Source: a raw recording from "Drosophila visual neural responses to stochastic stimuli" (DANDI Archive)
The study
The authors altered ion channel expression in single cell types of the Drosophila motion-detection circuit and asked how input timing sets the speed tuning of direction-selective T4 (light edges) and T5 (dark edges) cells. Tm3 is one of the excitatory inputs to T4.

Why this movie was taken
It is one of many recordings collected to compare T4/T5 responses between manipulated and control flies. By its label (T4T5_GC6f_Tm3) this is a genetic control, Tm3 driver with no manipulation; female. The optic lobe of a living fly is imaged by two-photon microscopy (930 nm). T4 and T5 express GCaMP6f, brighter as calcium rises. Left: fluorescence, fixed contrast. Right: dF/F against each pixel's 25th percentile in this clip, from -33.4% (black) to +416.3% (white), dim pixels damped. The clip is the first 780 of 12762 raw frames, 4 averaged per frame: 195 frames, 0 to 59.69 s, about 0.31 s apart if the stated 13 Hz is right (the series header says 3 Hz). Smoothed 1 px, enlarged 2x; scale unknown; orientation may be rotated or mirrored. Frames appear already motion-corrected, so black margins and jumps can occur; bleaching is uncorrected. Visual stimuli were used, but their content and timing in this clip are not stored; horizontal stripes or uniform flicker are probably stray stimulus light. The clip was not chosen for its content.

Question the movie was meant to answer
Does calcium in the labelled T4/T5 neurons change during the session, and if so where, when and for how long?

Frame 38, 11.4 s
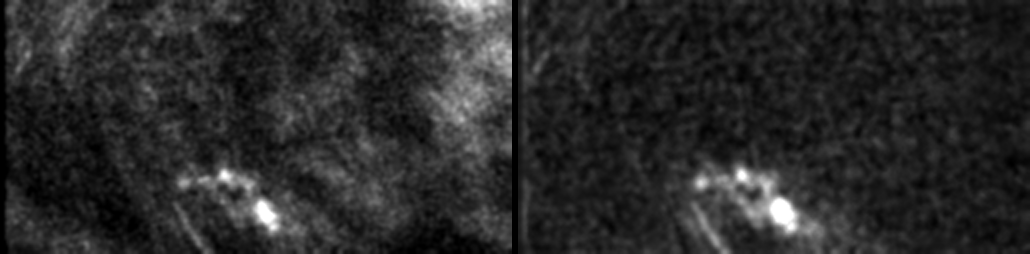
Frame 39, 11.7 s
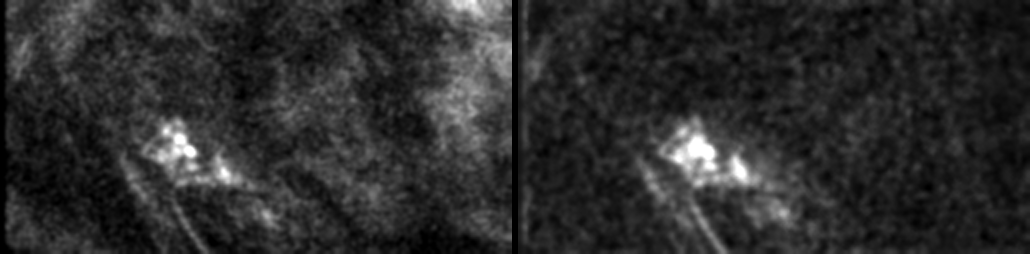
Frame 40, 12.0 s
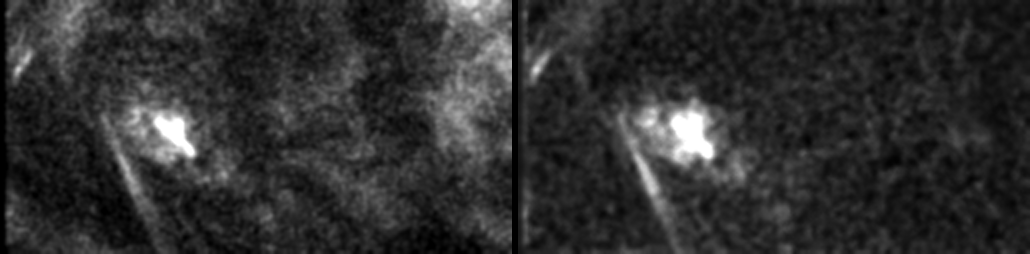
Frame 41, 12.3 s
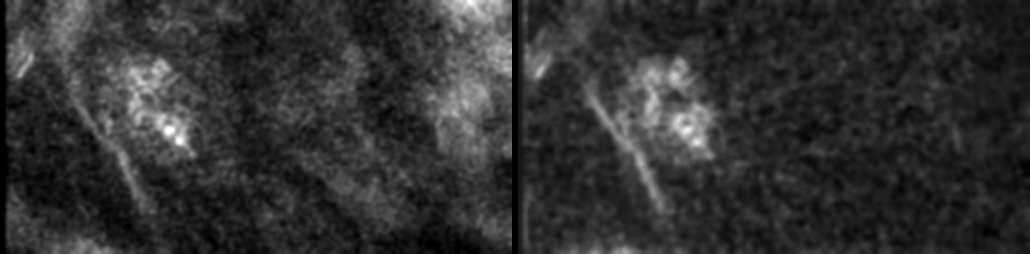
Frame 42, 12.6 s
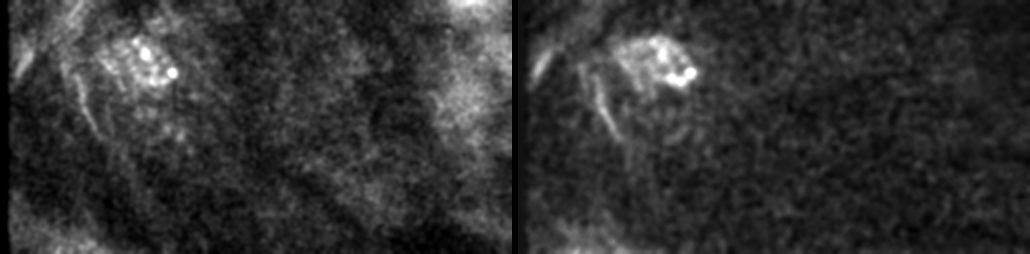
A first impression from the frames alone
Waves during rising and falling stray light light up different thin fibres, even at matched positions along the strip. Seen: with light rising (11.4-12.6, 33.8-34.5, 59.7 s) the fibres active beside the cluster are a steep pair close to the strip. With light falling (23.7, 46.5-46.8 s) the active fibres run at a shallower angle nearer the field edge. Matched cluster positions (11.4 vs 23.7 s; 34.5 vs 46.8 s) argue against a simple effect of where the edge is. The fibre set seems to follow light polarity, whereas the varicosity strip follows wave order. Known: T4 and T5 with the same preferred direction share a lobula plate layer but arrive from different neuropils. Inference: the two sets could be T4 and T5 axons or cell-body fibres, so polarity could be read from fibres in a mixed-label recording. The notes describe the fibres but not this split.

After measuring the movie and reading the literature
Light and dark edges light different fibre bundles
In one minute from one fly, three sweeps that brightened the scene and two that darkened it lit up largely separate groups of thin nerve fibres beside the motion-detecting terminals, probably those of the light-edge (T4) and dark-edge (T5) cells, and one of five other flies clearly showed a similar split.

T4 and T5 are the fly's first direction-selective neurons. T4 responds to moving light edges, T5 to dark ones, and both send terminals to the same direction-specific lobula plate layers (PMC7069908). The first reader proposed that, in a recording labelling both, polarity shows in the thin fibres beside the terminals.

Three tests of cell identity could not be run: there is no stimulus log, no T4-only or T5-only movie, and only 780 of 12,762 raw frames. The T4/T5 assignment is therefore inference.

What is seen: the minute holds three waves with rising and two with falling stray light, with polarity crossed against wave direction. Of four same-polarity pairs of fibre maps, all four overlap above chance; of six opposite-polarity pairs, five share no pixel and the sixth is at chance. Fibres defined in the second rising wave reach z 6.8 and 3.6 in the other rises and 0.3-0.4 in the falls. With the cluster at similar heights, the sets swap going up (frame 39 against 79) and going down (113 against 153). The terminal strips behave differently: their maps correlate by wave order.

Against a clean story: the two falls share only 35% of fibre pixels, so they use neighbouring, parallel fibres. The fibres of the first fall also rise to z 3.2 late in the first rise. Rise-fall map correlations are low but not significantly negative.

Of five other flies, one shows the split clearly, though its polarity is assumed from timing, and one partly. One goes against it, with rise and fall maps alike where the neuropil edge enters the zone. Two are uninformative, one through motion and one for lack of fall responses.

Could processing have made it? Averaging four frames, smoothing by one pixel and taking event maxima blur time and space equally for both polarities, and lateral shifts are under a pixel, so they are unlikely to create a swap. Hand-drawn zones, one optical plane and a short excerpt do limit how far it generalises, and axial movement was not measured.

The likely reason is ordinary anatomy. Electron microscopy puts T4 neurites in bundles to the medulla and T5 neurites in sheets to the lobula (PMC6797552), and sorting T4 from T5 by edge polarity in a mixed line is published practice (PMC5582866). What is left is the view of that sorting in separate fibres. I found no printed map of it, but the source paper could not be opened. This is a modest new case of known wiring, firm for this clip and not yet general.

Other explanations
1. Fibre choice follows wave position. Against: at y 71-85 the sets swap with polarity in both wave orders. About 3%.
2. Tissue or focus shift. Lateral shift <=0.8 px; +/-4 px does not align R2 with either fall, nor R1 with F2, though it brings R1-F1 to 50%. Axial shift was not measured; R1 and R2 share 81% with a fall between them, which argues against it. About 3%.
3. Falls are weaker, so fewer fibres cross threshold. Peak strip z is 18 and 17 in falls, 31, 27 and 26 in rises. This could hide weak steep fibres in falls but cannot create fall fibres that are silent in rises. About 2%.
4. Subtypes or retinotopic groups of one cell type take different paths. Fits the F1/F2 offset, not the rise-fall split. About 5%.
5. Another labelled cell type, or rising and falling stimuli at different visual positions. Not excluded without stimulus log and driver anatomy. About 7%.

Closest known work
Nearest: PMC5582866 (opened, passages): in a line labelling T4 and T5 together, ON and OFF edges were used to measure direction selectivity of T4 and T5 separately in lobula plate layers. Same mixed-label, polarity-sorting idea. Left as new: seeing the sorting in spatially separate neurites.
PMC6797552 (opened, passages): EM of the second chiasm; T4 fibres in medulla bundles, T5 fibres in lobula sheets, glia-separated. Gives the anatomy; no activity.
PMC7069908 (opened, passages; review): T4 prefer ON edges, T5 OFF edges; four layers by direction. No separate tracts in passages read.
PMC5047565 (opened, passages): T4/T5 terminal maps with gratings; no polarity split of fibres.
PMC5737883 (opened, passages): polarity-specific T4/T5 and dendrite imaging; no fibre split.
PMC6338461 (not opened; search hit): T4/T5 connectomes.

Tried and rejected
Simple edge-position account (rejected). Lateral tissue shift (rejected as main cause). Uncleaned masks in a larger zone gave a smaller angle gap, R3 49 deg; cleaned masks gave 57. Code errors in checks were rerun in checks. Shift-null correlations: same-polarity similarity holds (R1-R2 p 0.014, F1-F2 p 0.004), but rise-fall values (-0.03 to -0.20) are not significantly negative, so the maps are unlike rather than shown to avoid each other. Mid-field neuropil as lobula with T5 dendrites: fall-only here, but parts respond in rises in rec_15982815; other lobula plate layers fit better; left open.

